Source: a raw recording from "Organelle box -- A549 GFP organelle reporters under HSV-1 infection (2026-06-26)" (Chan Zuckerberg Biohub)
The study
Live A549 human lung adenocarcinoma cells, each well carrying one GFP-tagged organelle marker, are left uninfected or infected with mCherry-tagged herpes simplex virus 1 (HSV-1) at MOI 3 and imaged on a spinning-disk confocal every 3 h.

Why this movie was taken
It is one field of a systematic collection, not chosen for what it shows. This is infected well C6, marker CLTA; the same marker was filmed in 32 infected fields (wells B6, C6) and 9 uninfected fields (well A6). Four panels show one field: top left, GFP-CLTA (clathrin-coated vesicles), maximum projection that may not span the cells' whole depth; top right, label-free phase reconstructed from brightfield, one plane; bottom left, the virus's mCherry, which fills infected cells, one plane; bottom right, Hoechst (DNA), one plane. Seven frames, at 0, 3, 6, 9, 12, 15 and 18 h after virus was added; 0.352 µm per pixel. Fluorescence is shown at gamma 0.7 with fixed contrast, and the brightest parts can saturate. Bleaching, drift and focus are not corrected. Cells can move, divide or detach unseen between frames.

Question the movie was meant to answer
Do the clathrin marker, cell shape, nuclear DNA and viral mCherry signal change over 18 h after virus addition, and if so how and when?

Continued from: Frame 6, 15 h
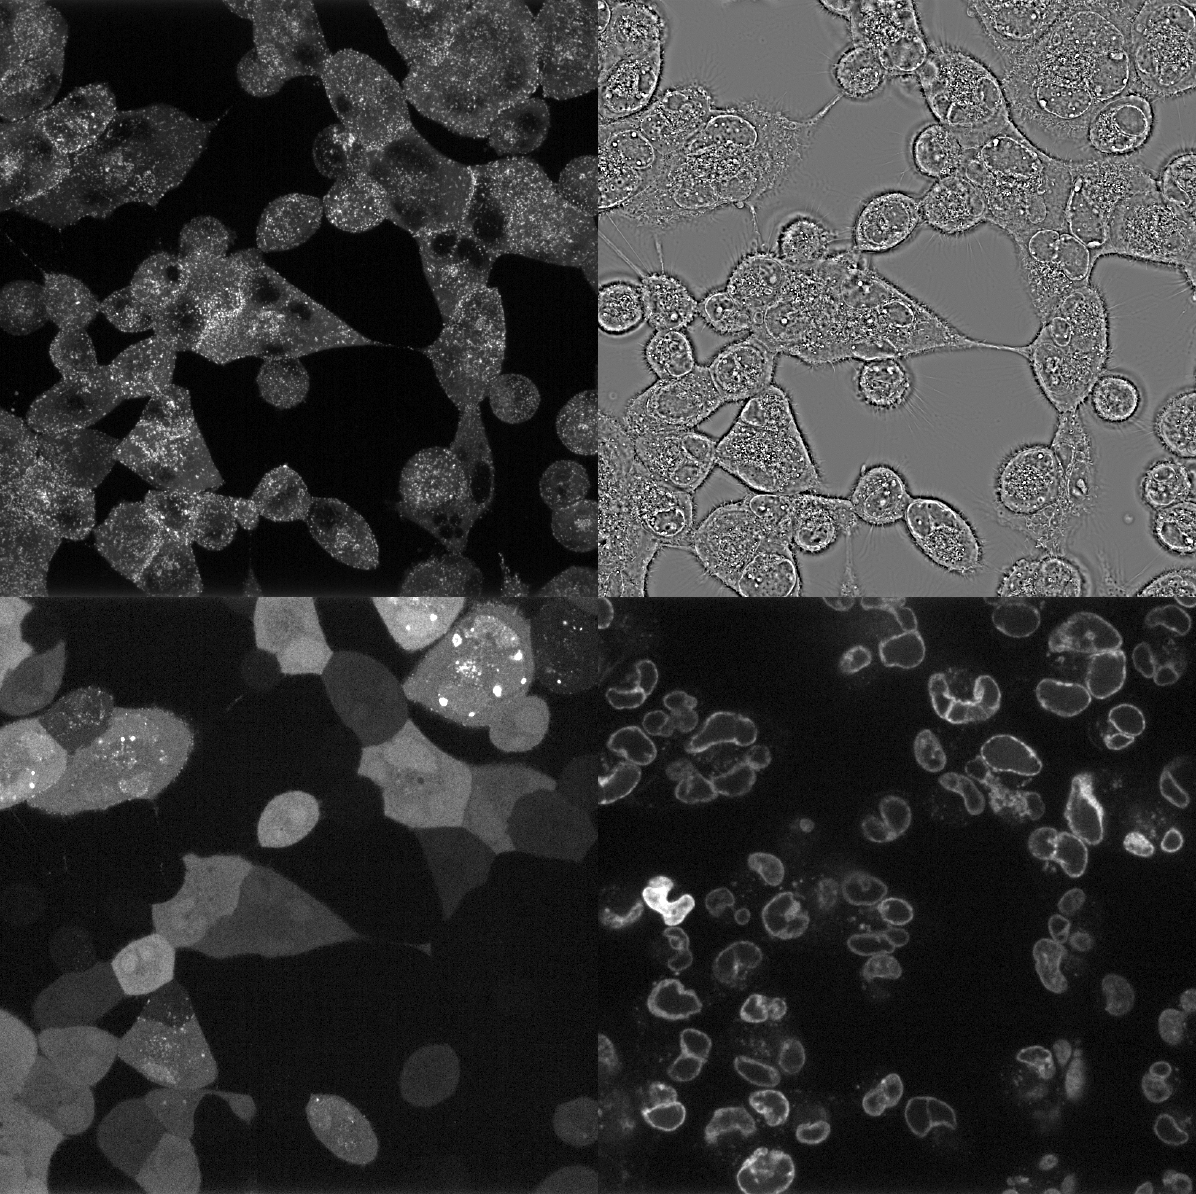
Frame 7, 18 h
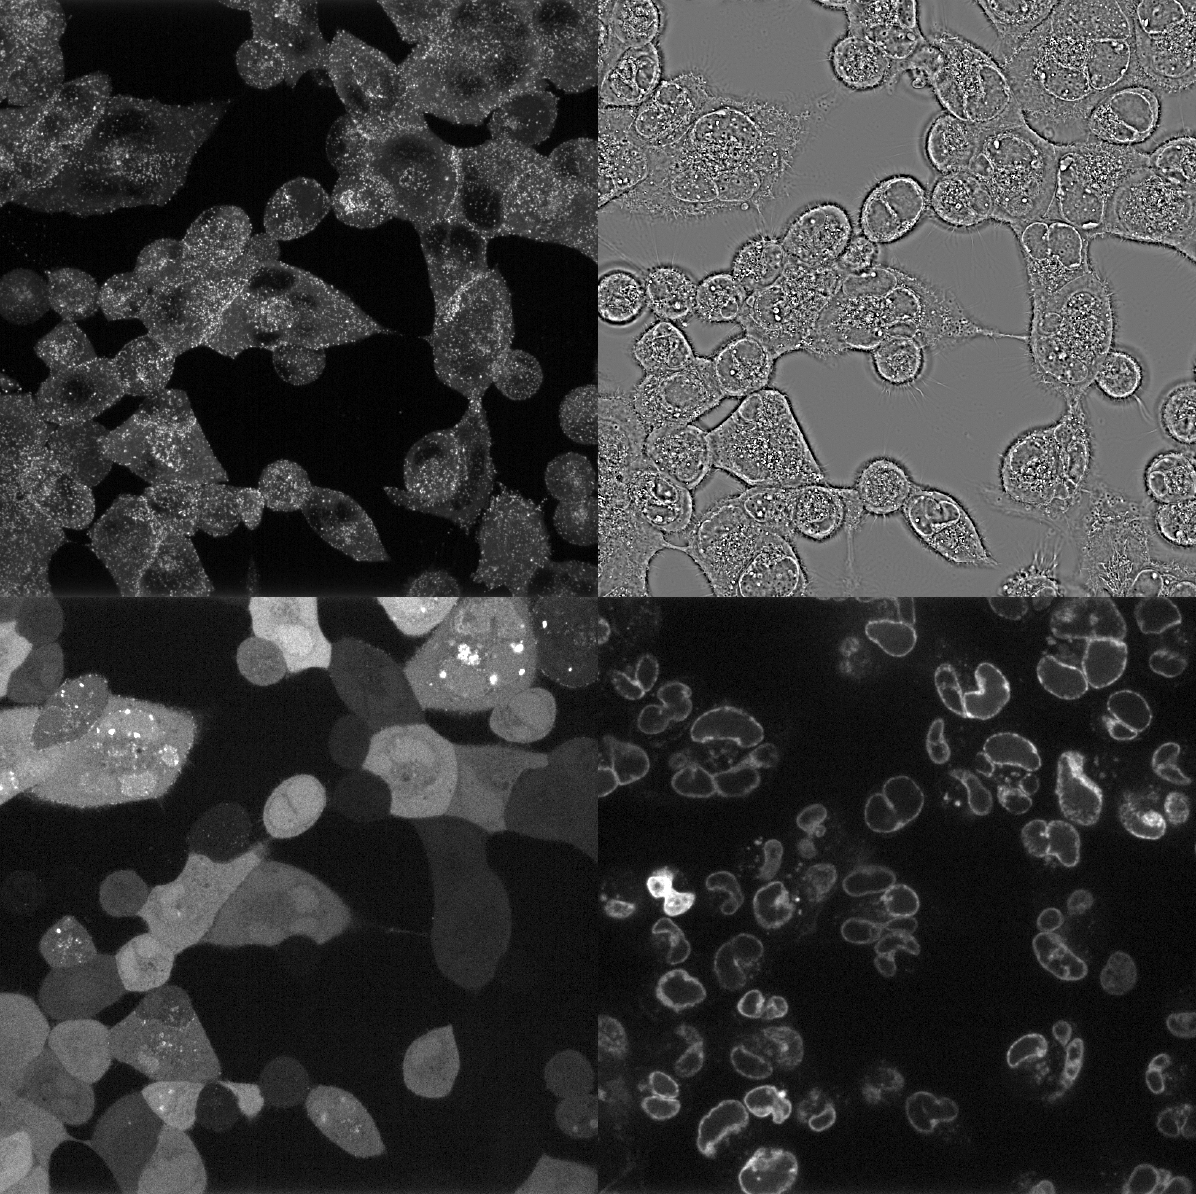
Viral gene expression is now widespread, still without wholesale cell loss: mCherry covers about 85% of the cell area, though nothing here reports whether progeny virus is made. mCherry has brightened in many infected cells and has appeared in several previously dark spheres, supporting early infection in at least some cells that rounded before their reporter was visible. mCherry also stands out more in some nuclei. The small central oval cell holds two nuclear bodies pressed together, with Hoechst marking their rims and partition; their combined cross-section is about half larger than at 15 h, so growing replication compartments probably swell them.

One faint mCherry-positive cell now abuts an equally bright cell below it that was dark at 15 h. HSV-1 glycoproteins can fuse cells, but the upper cell has not dimmed as simple sharing would predict, a phase and CLTA boundary still separates the two, and the lower cell's nuclei have become rimmed. Independent onset of infection is the better reading.

Detachment is not one-way: one round cell has become angular, and a flat mCherry-negative cell has spread into a gap. CLTA puncta remain abundant in infected cells, so clathrin assembly survives; compact clusters persist in a few cells, keeping central dispersal partial.

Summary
Clathrin triskelions assemble coats for endocytosis and for trans-Golgi/endosomal sorting. At 0 h, the nearly confluent A549 sheet showed scattered CLTA puncta plus juxtanuclear clusters, probably both pools. mCherry stayed at background through 3 h while gaps began opening. By 6 h a few cells expressed faint mCherry, and roughly a fifth of nuclei had dimmed centres, some with Hoechst drawn to their rims, probably by viral replication compartments pushing chromatin aside. Expression then spread asynchronously, from about a sixth of the cell area at 9 h to half at 12 h and 85% at 18 h. Rim-stained nuclei became the majority by 15 h. The sheet retracted into a network (12 h), then clumps of spheres and spread cells (15–18 h), yet some cells respread and there was no wholesale loss. CLTA puncta persisted, so coats probably still assemble, while compact central clusters became rarer. Viral gene expression thus coincided with nuclear remodelling and lost cohesion without erasing clathrin organization. Released virus was not measured.

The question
Largely answered. Viral mCherry clearly rises from 6 h to 18 h, cell by cell. Hoechst clearly shifts from filled nuclei (0 h) to rims, in some cells at 6 h and widely by 15–18 h; hollowing often precedes visible mCherry. Cell shape clearly changes: gaps at 3–6 h, a network at 12 h and clumps from 15 h, with open area rising from about 1% to 37–39%. Three uninfected fields did the reverse: their gaps closed, from 21–40% to 6% or less, at most 8% of nuclei scored hollow and mCherry stayed at background. Two further infected fields, one from another well, opened gaps and hollowed nuclei on a similar schedule. Retraction and hollowing therefore go with infection, although the uninfected fields began sparser and came from one well. CLTA changes modestly: puncta persist, while compact clusters fell to about a third or less (39 to 12 here) and did not fall in number in uninfected fields. Golgi dispersal is known in other HSV-1-infected cells (PMC5572415), but focus and thicker rounded cells still confound the size of the effect.

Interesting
1. Several spheres are nearly mCherry-negative at 15 h, and some become positive by 18 h. Early viral proteins may disrupt adhesion before the reporter is visible, or lost neighbours may cause rounding. The order is clear in some cells, the cause uncertain. Test: faster imaging with an immediate-early protein marker, plus UV-inactivated virus.

2. In some infected cells mCherry forms granules inside hollowing nuclei from 6 h, and at 9 h one multinucleate cell holds a hollow, granule-filled nucleus beside a filled one. Nuclei in one cytoplasm may start replication separately, and the granules may be aggregates of the tagged viral product. The location is clear, the identity unknown. Test: ICP8 and capsid staining, with z-stacks of multinucleate cells.

3. CLTA is concentrated along several borders between infected cells from 12 h, including the central pair at 15–18 h. This could reflect coats trafficking glycoproteins at contacts, or simply overlapping membranes in projection. The enrichment is visible; its meaning is speculative. Test: z-resolved imaging with AP-1, AP-2, junction and gE markers, and clathrin inhibition followed by spread assays.

